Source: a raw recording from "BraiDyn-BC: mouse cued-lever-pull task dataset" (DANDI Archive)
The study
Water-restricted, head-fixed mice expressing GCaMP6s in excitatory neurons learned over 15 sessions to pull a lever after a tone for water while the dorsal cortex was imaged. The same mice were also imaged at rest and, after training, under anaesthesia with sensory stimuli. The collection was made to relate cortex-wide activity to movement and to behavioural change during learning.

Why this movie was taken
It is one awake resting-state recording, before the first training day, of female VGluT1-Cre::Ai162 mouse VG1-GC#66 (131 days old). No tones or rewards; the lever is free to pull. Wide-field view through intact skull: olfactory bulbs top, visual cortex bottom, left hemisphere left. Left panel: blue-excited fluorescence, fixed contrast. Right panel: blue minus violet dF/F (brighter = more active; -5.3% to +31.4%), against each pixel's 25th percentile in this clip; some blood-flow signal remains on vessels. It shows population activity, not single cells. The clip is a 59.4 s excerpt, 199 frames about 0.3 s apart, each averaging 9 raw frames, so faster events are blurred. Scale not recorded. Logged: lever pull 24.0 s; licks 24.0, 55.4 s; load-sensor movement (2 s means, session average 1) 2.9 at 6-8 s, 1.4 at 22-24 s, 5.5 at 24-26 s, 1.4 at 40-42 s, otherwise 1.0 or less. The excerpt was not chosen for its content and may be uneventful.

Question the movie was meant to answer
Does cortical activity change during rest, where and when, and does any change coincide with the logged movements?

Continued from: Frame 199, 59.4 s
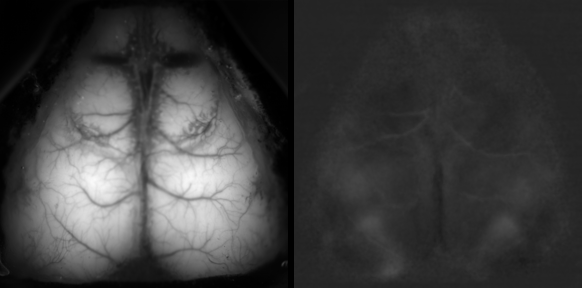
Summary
Excitatory neurons across the dorsal cortex alternate between quiet periods, regional activity and brief, largely bilateral activations. GCaMP6s reports these as summed, slowly decaying calcium signals. Shared thalamic or arousal drive and callosal links probably synchronise the hemispheres, while sensory, motor and local inputs shape each event.

Broad activation accompanied movement at 6.9-7.2 s, recurred in two waves at 12.6 and 14.4 s, and at 18.6-18.9 s was led by anterolateral frontal cortex. The strongest body-related response, in probable limb somatosensory cortex, came with the lever pull and lick at 24.3-24.6 s, then moved backward before ending by 26.4 s. Abrupt bursts followed at 27.6, 36.6 and 48.0 s, led by visual and posterolateral cortex; the second was the largest cortex-wide event of the excerpt. A body-related event filled 39.9-40.8 s and a frontal one 42.3-42.6 s. Visual cortex fired almost alone at 49.5 s, and at 51.9-53.1 s activity passed from visual to frontal to somatosensory cortex. Between events, activity shifted among local networks. Some troughs, as at 37.8 s, were probably deepened by blood volume; others, as at 49.2 s, show little sign of it. Weak paired foci in or near visual cortex remained at 59.4 s.

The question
Partly answered. Cortical activity clearly changes during rest, across all visible regions and usually on both sides. Whether it follows movement depends on the region. Over the thirty 2 s bins, probable limb somatosensory cortex tracks the load sensor closely (r = 0.87, and 0.60 without the two highest-movement bins), the olfactory bulbs (0.77) and posterolateral cortex (0.80) also do, while anterolateral frontal (0.26) and retrosplenial cortex (0.23) hardly do. The somatosensory link repeats in another resting mouse (0.86) and in this mouse during the task (0.77). Events coincide with movement at 6.9-7.2 s, 24.0-25.8 s (pull, lick and the largest load-sensor value) and, less certainly, 22.2-22.8 and 39.9-40.5 s.

Movement is not required for a large event. Averaged over dorsal cortex, the bursts at 36.6 s (17%) and 48.0 s (15%), without elevated movement, exceed those at 7.2 s (14%) and at the pull (12%), and 27.6 and 52.2 s (12-13%) match them. The 55.4 s lick preceded only local right visual and frontal activity. Cortex appears to begin rising about one frame before the logged pull, but one pull and 2 s movement bins cannot establish order, and whisking and sniffing were unmeasured.

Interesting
1. The olfactory bulbs follow probable limb somatosensory cortex by about 0.3 s (r = 0.72), with a similar 0.3-0.6 s lag in the two comparison movies (0.80, 0.71), which explains why they often brighten as cortex falls (19.2-20.1, 37.5 s). They also ignore some bursts at onset (36.6, 52.2 s). Sniffing tied to body movement could drive both; irregular bulb activity in awake mice is largely predicted by sniff timing (PMC3610170). Confidence is high for the lag, low for cause. Record respiration, then block the nostrils.

2. Retrosplenial and limb somatosensory cortex oppose each other only relative to the rest of cortex. Their raw signals rise together (r = 0.45), but with the cortex-wide average removed they are anticorrelated here (-0.61), in another resting mouse (-0.39) and in the task (-0.66). Internal and body-driven states may compete. Confidence is moderate for the pattern, low for competition, because removing an average favours negative values and sinus blood may contribute. Test whole sessions, then silence either area.

3. Three bursts led by visual and posterolateral cortex rise within one frame, last about 0.5-0.8 s and differ in shape; at 48.0 s the visual cores are weaker than the surrounding belt. Thalamic or arousal drive is likely; illumination is not, since the surround changes only as scattered light would. Large, brief, widespread events caused by the sensor line itself are known in some GCaMP6 mice (PMC5604087), although that study gives no evidence for this cross. The varied shapes argue weakly against it. Confidence is moderate for recurrence, low for mechanism. Image faster in darkness with pupil tracking, and record field potentials and visual thalamus.

